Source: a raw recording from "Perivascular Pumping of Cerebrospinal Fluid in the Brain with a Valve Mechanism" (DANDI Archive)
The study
The authors use two-photon microscopy in living mice to image penetrating branches of the middle cerebral artery at two depths (0 and 100 µm), with whisker air puffs to study the blood-flow response to neural activity. They ask how arterial wall motion could affect cerebrospinal fluid in the spaces around these vessels.

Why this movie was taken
It is one of many recordings in a collection covering several mice and both depths; nobody chose it for what it shows, and it may be uneventful. It shows male C57BL/6JRj mouse 310, 104 days old, recording 10, at 100 µm (depth from the session name; the file's stock text says 0 µm). A penetrating artery is seen in cross-section as the round profile near the centre, with other vessels around it. FITC in the blood makes lumens bright, so their width reports diameter; vessel wall and cerebrospinal fluid are not labelled. One grayscale panel, 180 frames over 90.72 s, each averaging 30 raw frames (about 0.5 s), so heartbeat pulsation is not resolved. Protocol timing: baseline 0-30 s, air puffs 30-60 s, no stimulus 60-91 s. Contrast is fixed; motion and bleaching are uncorrected. Comb-like edges are a scan artefact. Scale not recorded.

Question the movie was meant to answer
Does the width or brightness of the central artery, or of the vessels around it, differ between baseline, air puffs and the period afterwards, and if so when and where?

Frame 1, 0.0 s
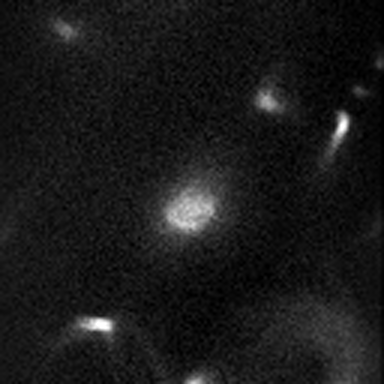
The penetrating artery carries blood from the pial surface down into the cortex, and here the FITC-filled plasma shows its lumen cut across as a slightly oval profile about one-seventh of the field wide. Its wall is unlabelled: endothelium encircled by smooth muscle, whose tone sets the calibre, with a fluid-filled perivascular space probably lying just outside. The smaller, short or curved profiles around it are probably capillaries or other small vessels crossing the focal plane, each visible only where it lies in focus. The broad faint arc on one side is probably a larger vessel out of focus.

In other work, whisker stimulation activates barrel cortex, and neurons, astrocytes and endothelium signal the smooth muscle to relax, so arterioles widen within a second or two. A widening artery would press on the surrounding fluid, which is why wall motion matters here. The puffs at 30-60 s test for that dilation, and the later period for recovery.

At this moment the animal is in baseline, with no puffs. The artery is open and filled with plasma dye, and the small vessels are perfused or at least dye-filled. The soft halo around the lumen is probably out-of-focus dye, so it should not be read as perivascular fluid. One frame cannot reveal tone or slow spontaneous vasomotion; this width is only the starting reference.

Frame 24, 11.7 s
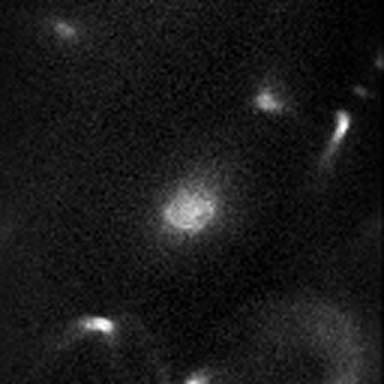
The penetrating artery holds a nearly steady calibre through this stretch of baseline, so its smooth muscle is probably keeping a stable resting tone. The lumen keeps its oval outline and place. It sits only 1-3% wider between about 2 and 8 s and has lost that by 11 s, too small a swing to call dilation. Arterioles in other cortical recordings drift slowly without stimulation, at around 0.1 Hz, and any such vasomotion here is within a few percent.

The mottled plasma signal inside the lumen rearranges from frame to frame without a trend, probably from photon noise and unlabelled red cells passing. The straight capillary shows the opposite: its plasma is broken into a bright segment, a dim patch and a spot at the field edge, separated by sharp-ended dark gaps that do not move in any frame. Moving cells would blur over half a second, so blood in this capillary is probably stalled, with cells standing in the gaps, although stretches lying out of focus could look similar. The other small vessels stay in place with slight flicker, so the tissue is steady enough for this width to serve as a resting reference.

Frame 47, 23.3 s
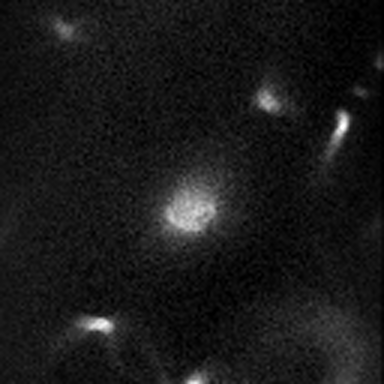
The penetrating artery is still holding its resting calibre late in baseline, so its smooth muscle shows no net relaxation or constriction from 11.7 to 23.3 s. The lumen looks slightly rounder at the end, with its upper margin blending more into the halo, but the edge varies about as much between neighbouring frames, so this is not dilation. The plasma signal inside keeps its overall brightness, which gives no sign of dye loss or bleaching large enough to see by eye.

The small vessels also stay in place and dye-filled. The curved segment below the artery brightens briefly near 17 s and then returns, probably because red-cell content or focus fluctuated, rather than because the vessel widened. With artery and neighbours both steady, any slow vasomotion remains below what the eye can resolve, and a sustained widening during the puffs would have to exceed this frame-to-frame variation to count as a response.

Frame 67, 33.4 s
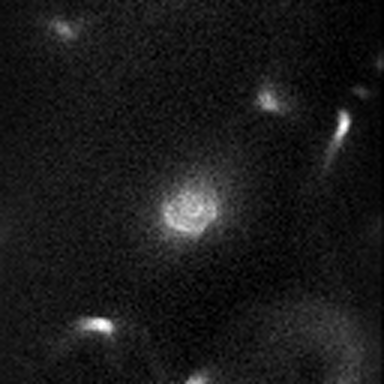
The penetrating artery is probably starting to dilate about 3 s into the air puffs. Its lumen stays within about 2% of its baseline calibre up to 32.4 s, is about 5% wider at 32.9 s and about a tenth wider at 33.4 s, with a fuller, better-defined outline. The rise therefore begins about 2.5-3 s after puff onset and rests on two successive frames. If it persists, smooth muscle relaxation driven by whisker-evoked activity is the likely cause, although spontaneous vasomotion could also contribute.

Plasma signal in the lumen now forms a faint ring-like pattern, perhaps because of how red cells are distributed across the flow, or just noise or focus. Overall lumen brightness does not clearly rise.

The small vessels show no clear widening. The straight capillary keeps its gaps and its dim patch in the same places, so its blood is probably still standing. Its tail sharpens slightly, and slight tissue or focus movement could also sharpen the artery's edge.

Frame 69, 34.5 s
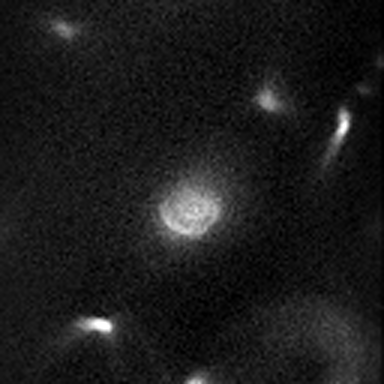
The penetrating artery is now dilating: its lumen widens stepwise through 34.0 and 34.5 s, ending roughly a tenth wider than at 33.4 s and probably about a fifth wider than late in baseline. Opposite walls move outward, so this is expansion rather than sideways drift. Three successive widening frames, 3-4.5 s into the puffs, strengthen the earlier tentative reading. Smooth muscle is probably relaxing in response to whisker-evoked activity, letting arterial pressure stretch the wall outward, though a spontaneous vasomotor swing is not excluded. The moving wall would press on any surrounding fluid, which is unlabelled here.

Plasma signal outlines the lower lumen edge more strongly, perhaps a cell-poor layer along the wall, while overall lumen brightness changes little. The small vessels do not clearly widen; the curved one brightens and the straight one shifts slightly, so small tissue or focus movement may contribute, but would not easily explain the artery's selective, progressive growth.

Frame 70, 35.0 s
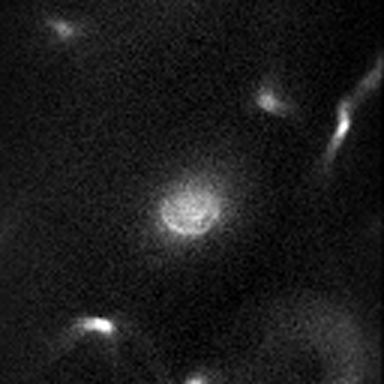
Blood in the straight capillary probably starts moving again just as the artery reaches its widest. Within half a second both dark gaps disappear and a fainter, even signal fills the capillary's continuation, away from the artery, to the field edge, where only a small dim patch lay before. An even, dimmer fill is what moving red cells and plasma would give when averaged over half a second, and dilation upstream raises the pressure that could free standing cells. The nearby blurred vessel and the other small profiles change no more than they do between other frames, so a general shift in depth is a weaker explanation, though a local tilt is not excluded. The capillary need not have opened wider, and its bright segment is no broader.

The penetrating artery keeps the calibre reached at 34.5 s, about a fifth above baseline, with no further dilation, so its smooth muscle remains relaxed. The dilation came before the capillary changed, which also argues against one focus shift producing both.

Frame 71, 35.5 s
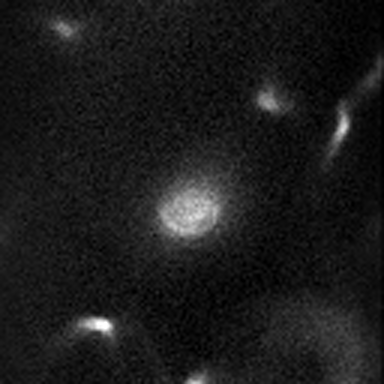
The straight capillary's blood is probably moving unevenly, while the penetrating artery stays dilated. Within half a second the capillary's bright segment loses about a quarter of its signal and its continuation dims most where the two meet, although the stretch at the field edge stays lit. A group of red cells displacing dyed plasma would dim the vessel like this. The neighbouring vessels do not reverse with it beyond their usual flicker, so a return of the whole tissue to an earlier depth is unlikely.

The artery's lumen remains about 18% wider than baseline, at most a point or two below its width at 35.0 s and within frame-to-frame variation. Focus therefore looks unlikely as the main cause of its widening, and smooth muscle is still largely relaxed about 5.5 s into the puffs. A spontaneous vasomotor swing could still contribute.

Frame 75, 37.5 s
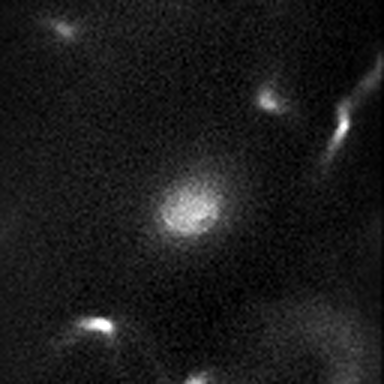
The penetrating artery begins to narrow again 6-7.5 s into the puffs, so its smooth muscle is probably regaining tone while stimulation continues. Its lumen falls from about 18% above baseline at 35.5 s to about 14% or less at 37.5 s, through a steady run of frames. The dilation is therefore a peak rather than a plateau. Its lower margin softens and the rim-like plasma pattern gives way to mottling, which could reflect red-cell distribution, noise or focus. Fading neural drive or a slow vasomotor swing could produce this early decline.

The straight capillary's continuation is filled in every frame from 36.0 to 37.5 s, while its bright segment flickers by up to a quarter from frame to frame. Both fit red cells and plasma moving through it again, without clear widening. The curved vessel below the artery becomes 20-30% brighter than in baseline around 36-37 s without clearly broadening, through a small gain in width, plasma content or focus. The other small vessels show only slight flicker.

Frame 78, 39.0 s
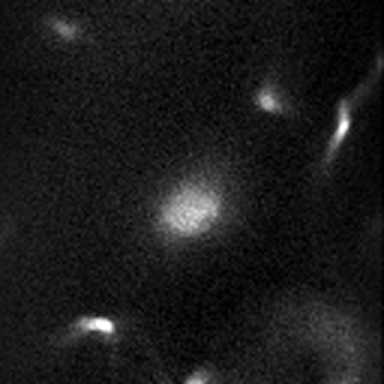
The penetrating artery keeps narrowing 7.5-9 s into the puffs, so its smooth muscle is regaining tone under continuing stimulation. The lumen drops from about 14% above baseline at 37.5 s to about 9% at 39.0 s, so half the dilation has gone within 5 s of its peak. This smooth decline over several frames does not fit sustained full relaxation. It could reflect adapting neural drive, an active return of tone, or the falling side of a vasomotor swing.

The straight capillary's continuation stays filled through 38.5 s, then goes nearly dark near the field edge at 39.0 s, while its main segment is bright and no narrower. The neighbouring vessel changes no more than usual in that frame, so cells entering that stretch explain the dimming better than a depth shift. The curved vessel stays brighter than in baseline. No small vessel clearly widens.

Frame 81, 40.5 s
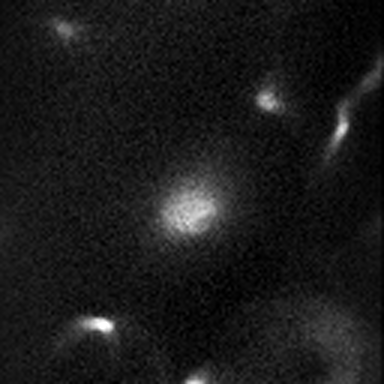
The penetrating artery continues to narrow slowly 9-10.5 s into the puffs, so its smooth muscle has recovered most of its resting tone. The lumen passes from about 9% above baseline at 39.0 s to about 7% at 40.5 s. Each step is within frame-to-frame variation, but it continues a decline running since 35.5 s, so this is partial recovery under continuing puffs rather than a plateau.

The straight capillary's continuation refills at 39.5 and 40.0 s and stays visible, so its darkening at 39.0 s was brief. The main segment then loses about a third of its signal at 40.5 s without narrowing. Opposite changes in two parts of one capillary, with the neighbouring vessel and the curved one changing little in the same frame, fit red cells displacing plasma as they pass. A very local tilt is harder to exclude. Nothing here shows capillary dilation or a general change in plasma signal.

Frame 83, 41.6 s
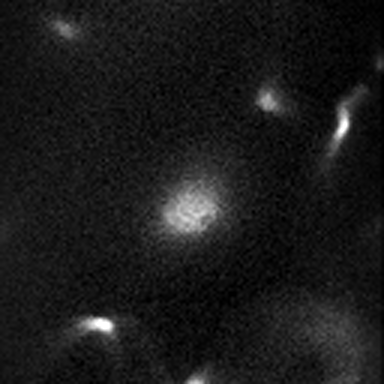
The penetrating artery holds a small residual dilation 10.5-11.6 s into the puffs, so its smooth muscle has regained most, but not all, of its tone. Its lumen at 41.6 s is about 6% wider than baseline, much the same as at 40.5 s. The fast part of the recovery is over, about 7 s after the peak, although the puffs continue. That time course fits an onset response that adapts, or one vasomotor swing, better than sustained neurovascular drive.

The straight capillary's main segment brightens again and steadies over both frames without widening, while its continuation fades at 41.1 s. By 41.6 s it has broken into a short hooked stub and a spot at the field edge with a sharp dark gap between. Flow has probably stopped again, with blood cells standing in the gap. The other small vessels change only slightly in these frames, so a depth shift of the whole tissue is the weaker explanation.

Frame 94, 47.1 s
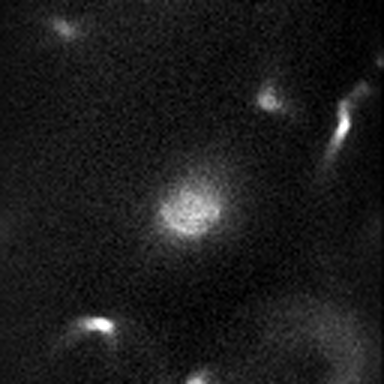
The penetrating artery dilates a second time 16-17 s into the puffs. Its lumen sits only 4-7% above baseline from 41.6 to about 45.6 s, then widens to about 7% at 46.1 s, 10% at 46.6 s and 17% at 47.1 s, with both side edges and the lower edge moving out. The rise is as fast as the first, so smooth muscle has probably relaxed again in a fresh event rather than held one steady response. A renewed burst of whisker-evoked activity, body movement or a vasomotor swing could each trigger it; in other work fidgeting strongly drives haemodynamic signals (PMC8802326).

The straight capillary keeps its hooked stub, dark gap and edge spot unmoved from 41.6 to 47.1 s, and its main segment is steady and bright, as expected if its blood is standing. The neighbouring vessel looks slightly ring-like at 47.1 s, within its usual flicker. The curved vessel brightens again toward 47 s after dimming somewhat, without clear widening.

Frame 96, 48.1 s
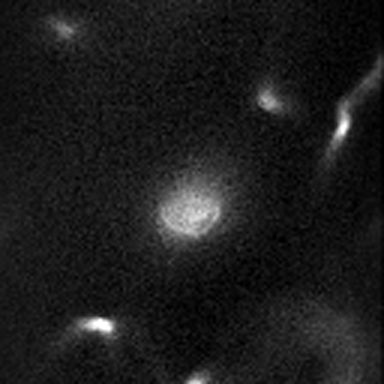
The penetrating artery reaches the peak of its second dilation 17-18 s into the puffs, so its smooth muscle is about as relaxed as at the first peak. Both side edges move farther out by 47.6 s and stay there at 48.1 s, with the lumen about 21% wider than baseline, against about 20% at 34.5 s. Four successive widening frames make this a clear event. Slow vasomotion or a fresh bout of neural or motor activity could produce it, and the moving wall would again press on any surrounding fluid. Lumen brightness does not clearly change.

The straight capillary's gap closes at 47.6 s, and its continuation is filled evenly to the field edge in both frames while its main segment dims slightly. As at 35.0 s, standing blood probably starts moving when the artery reaches its widest. That repeated timing suggests that upstream dilation, by raising perfusion pressure, pushes the cells on, although two coincidences do not prove it. The neighbouring vessel changes little in the same step, and no small vessel clearly dilates.

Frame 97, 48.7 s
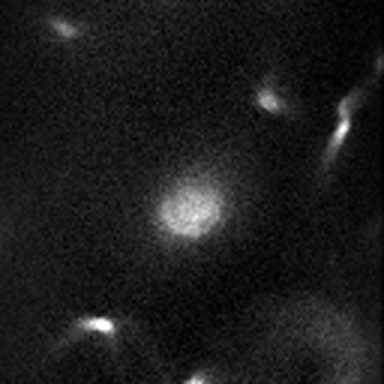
The penetrating artery stays at its second peak 18.7 s into the puffs, about a fifth wider than baseline, so its smooth muscle has not yet regained tone. Its side and lower edges hold their places from 48.1 to 48.7 s. The upper part of the lumen looks fuller, but it blends into the halo and cannot be called further dilation. The plasma signal inside is evenly mottled.

The straight capillary's continuation darkens again within this half second, leaving a stub, a very faint link and a spot at the field edge. Its main segment also loses over a tenth of its signal, with a short darker notch near the end facing the stub. Blood cells passing or settling in the vessel would produce a dark notch and gap together, and the flow released about a second earlier is probably stopping again while the artery is still wide. The neighbouring vessel changes little. No small vessel clearly widens.

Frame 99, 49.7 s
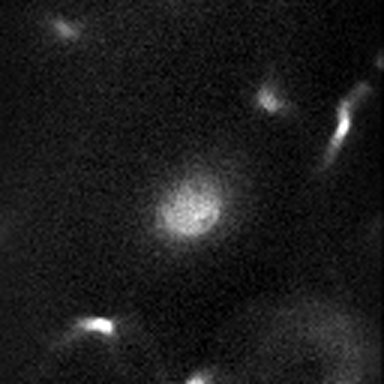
The penetrating artery begins to narrow from its second peak, so its smooth muscle is probably starting to regain tone 19-20 s into the puffs. The lumen falls from about 21% above baseline at 48.7 s to about 18% at 49.7 s, a small step but seen in both new frames. The plasma inside stays mottled, with no clear overall change in brightness.

The straight capillary's main segment regains its brightness and its bright stretch lengthens away from the artery, the dark notch is gone, and the hooked stub stands out more. The gap beyond the stub is dark again, with only the spot at the field edge beyond it. The same broken pattern now holds through both frames, so blood in this capillary has probably come to rest, with cells in the gap. The curved vessel remains about a quarter brighter than in baseline. No small vessel clearly dilates.

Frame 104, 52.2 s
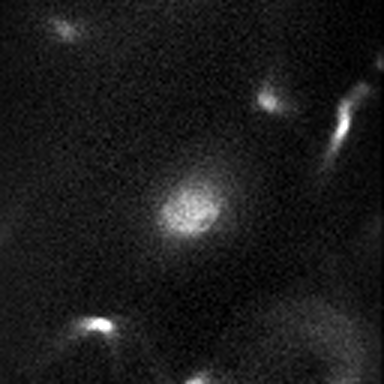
The penetrating artery narrows clearly about 20-22 s into the puffs, so its smooth muscle is regaining tone after the second peak. The lumen falls steadily from about 18% above baseline at 49.7 s to about 15% at 50.7 s and 11% at 52.2 s. The lower edge and the side facing the straight capillary draw in most, and the opposite side slightly, so this is not simply sideways movement. The decline resembles that after the first peak, as if each dilation were a separate transient of several seconds. Plasma brightness inside shows no clear trend.

The straight capillary keeps its hooked stub and its gap toward the field edge in every frame, so the gap has now lasted about 3.5 s. With its main segment equally steady, blood in this capillary is probably standing. A sloping vessel leaving the focal plane could also leave a gap, but the same stretch was filled at 47.6-48.1 s with little change in its neighbour. No small vessel clearly widens.

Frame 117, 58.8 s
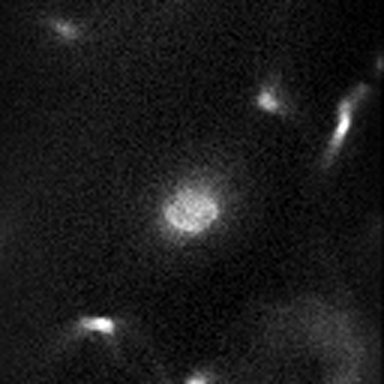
The penetrating artery keeps a modest dilation toward the end of the puffs, and its smooth muscle regains little further tone. Its lumen falls from about 11% above baseline at 52.2 s to about 8% near 54 s, rises again to about 11% at 56-58 s, and is back near 8% at 58.8 s. The small third rise depends on how the dye edge is drawn, so it is only possibly another weak dilation. Most of the second dilation was already lost by 54 s. Weakening neurovascular drive or slow vasomotion could explain this. Because it precedes puff end, it cannot be recovery from the stimulus stopping.

The straight capillary keeps its hooked stub and gap in all the frames, about 10 s in total. Cells merely passing now look unlikely; blood standing in the capillary explains so fixed a pattern, although a sloping vessel leaving the focal plane is not excluded. The curved vessel stays about 15-20% brighter than in baseline. No small vessel clearly widens.

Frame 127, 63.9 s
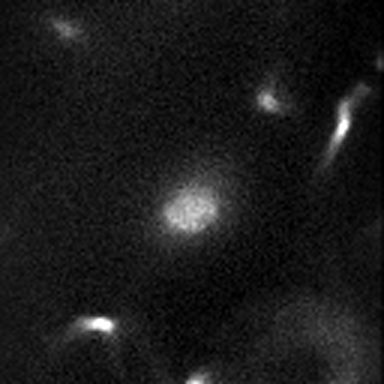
The penetrating artery narrows slowly as the puffs end at 60 s and for the next 4 s, so its smooth muscle is gradually regaining tone without an abrupt change at the offset. Its lumen goes from about 8% above baseline at 58.8 s to about 6-7% at 60 s and about 4% at 63.9 s. In other work arterioles relax back over several seconds after a stimulus, and this slow fall fits that. It also continues a decline that began before 60 s, so the two cannot be separated. The lumen is again about one-seventh of the field wide, close to baseline but not clearly fully recovered.

The plasma signal in the artery looks slightly softer and dimmer by 63.9 s. The curved vessel loses its extra brightness over the same seconds and is back near its baseline level, falling together with the artery. The straight capillary's hooked stub and gap persist, so its blood is probably still standing, and no small vessel clearly widens or narrows.

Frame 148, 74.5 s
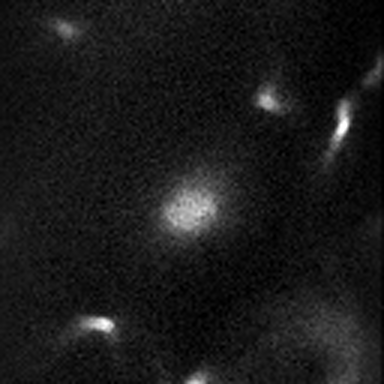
The penetrating artery completes its return to resting calibre between 4 and about 9 s after the puffs, so its smooth muscle has recovered its tone. Its lumen falls from about 4% above baseline at 63.9 s to about 1% by 68 s, then stays within about 2% of baseline to 74.5 s, with no clear rebound constriction. The upper margin looks slightly fuller near 73 s but blends into the halo. This last recovery is slow and small, since most of the narrowing came before the puffs ended.

The straight capillary keeps its stub and gap through 74.0 s, then changes in one frame at 74.5 s: the stub's outer part disappears while dyed plasma reappears in the stretch nearer the field edge. The gap has in effect moved along the vessel toward the main segment, which itself stays bright and no wider. A blood cell lodged for about 25 s and then displaced could explain this. The artery is not dilating now, so this movement has no upstream trigger that can be seen. A small local tilt remains possible, but the neighbouring and curved vessels barely change.

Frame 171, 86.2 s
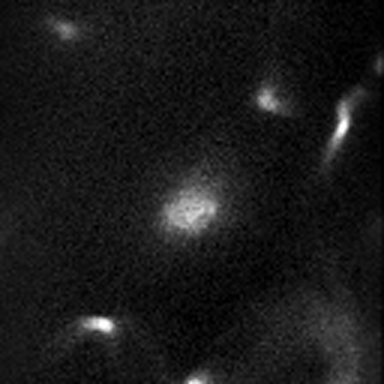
The penetrating artery keeps its reduced calibre from 14.5 to 26 s after the puffs, so its smooth muscle shows no late constriction or second dilation. Its side edges stay about as far apart throughout. At 86.2 s the lumen looks slightly flatter, but only where its upper margin fades into the halo. Plasma brightness shows no clear trend.

The straight capillary's gap moves back and forth. The stub returns by 76.5 s, is gone at 80.1 s while dyed plasma fills the stretch nearer the field edge, then a faint link joins the two by 84.1 s before the hooked stub and gap reappear at 86.2 s. One cell lodged and then displaced, as I suggested at 74.5 s, is therefore too simple. Blood cells moving intermittently in slow flow could produce this, as could small depth shifts along a sloping vessel; the steady artery and curved vessel, and little-changed neighbour, lean toward the former. The capillary's main segment does not clearly widen.

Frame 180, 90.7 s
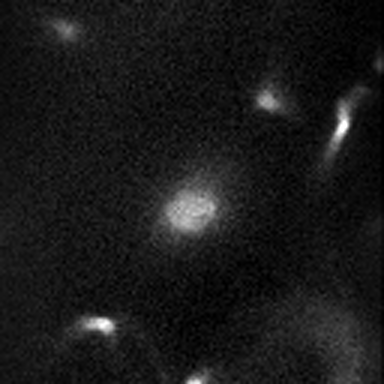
The penetrating artery stays at its resting calibre to the end of the recording, about 31 s after the puffs, so its smooth muscle is probably holding a stable tone. Its lumen lies within about 3% of baseline, and its plasma brightness shows no trend.

The straight capillary keeps its hooked stub and gap throughout this interval, so its blood is probably standing again. The other small vessels only flicker.

Over the whole recording, the artery dilated twice during the puffs: to about 20% above baseline at 34.5 s, falling to about 5% by 42-45 s, and again to about 21% at 47.6-48.7 s, falling to about 8% by 54 s. A weak third rise near 57 s is uncertain, and it reached baseline near 68 s. The first rise, 2.5-3 s after puff onset, fits neurovascular dilation; the second could be renewed drive, movement or vasomotion. The curved vessel brightened during the puffs without clear widening, and the straight capillary's standing blood probably moved briefly at both arterial peaks. The response of the perivascular fluid cannot be seen here.

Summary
The penetrating artery delivers blood from the pial surface into the cortex, and its smooth muscle sets its calibre. In other work, whisker-evoked activity relaxes that muscle, and the widening wall would press on surrounding fluid. Here FITC in plasma shows only the lumen. The artery held its calibre within about 3% through baseline and until 32.4 s. It then dilated twice during the puffs. The first dilation rose from 32.9 s to about 20% above baseline at 34.5 s and fell back to about 5% by 42-45 s. The second rose from 46 s to about 21% at 47.6-48.7 s and fell to about 8% by 54 s. A small rise near 57 s is uncertain. The artery narrowed slowly through puff end, reached baseline near 68 s and stayed there. Smooth muscle probably relaxed and regained tone each time. The straight capillary's plasma was broken by unmoving dark gaps from 0 to 34.5 s. Its continuation filled at 35.0-41.1 s (with a brief break at 39.0 s) and at 47.6-48.1 s, beginning at each arterial peak, and shifted again at 74.5-85.7 s without dilation. Its blood was probably stalled and moved intermittently.

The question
Largely answered for this recording. The central artery's lumen was wider during the puffs than before or after, but as two transients rather than a plateau: compare 0.0 s with 34.5 s, 43.6 s, 48.1 s and 90.7 s. Opposite edges moved outward, so sideways drift does not explain it. Its lumen brightness stayed within a few percent. The curved vessel below the artery became up to 20-30% brighter from about 35 s, dimmed partly near 43 s, and returned near baseline by about 63 s, without clear widening; a change too small to resolve, plasma content or focus could explain that. No other small vessel clearly changed width. Another recording of this site, in the same mouse, shows one dilation of about 27% near 35 s that is over by 45 s, so the onset response repeats and the second does not. Of two other mice, one shows repeated dilations about 9 s apart, the last after the puffs, and one shows none. An evoked origin is therefore well supported for the first dilation in this mouse and less so for the second. Perivascular fluid is unlabelled.

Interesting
1. The artery dilated twice under one 30 s train, at 34.5 s and again, equally strongly, at 47.6-48.7 s. In other awake mice, responses to 30 s of puffs have an early and a late component (PMC9780254), but those build up rather than fall back between. Renewed drive, movement (PMC8802326) or vasomotion could explain the second peak here. I am sure of both dilations, unsure of the second one's cause. Test: repeated trials with puff times, body-movement video, neuronal calcium imaging and unstimulated controls.

2. The straight capillary's gaps were fixed for 34.5 s, vanished at 35.0 s as the artery peaked, returned by 41.6 s, and vanished again at 47.6 s at the second peak. Stationary red-cell shadows are how stalls are recognised in other work, where most last under 8 s (PMC10495839). Upstream dilation may have pushed standing cells on. Neighbouring vessels hardly changed at these steps, against a whole-tissue depth shift. However, the outer gap sits in the same place in the other recording of this site, so either cells lodge repeatedly at a narrow spot or part of the vessel dips out of focus. I am sure of the changes, moderately sure of stalling, unsure of the link to dilation. Test: fast line scans of red-cell flux with small z-stacks.

3. The lower edge of the lumen had a brighter plasma rim at 33.4-34.5 s, as the artery widened, and it was gone by 36.0 s. It could be a transient cell-poor layer along the wall, but noise or focus could produce it; my confidence is low. Test: unaveraged frames with labelled red cells and averaged radial profiles.

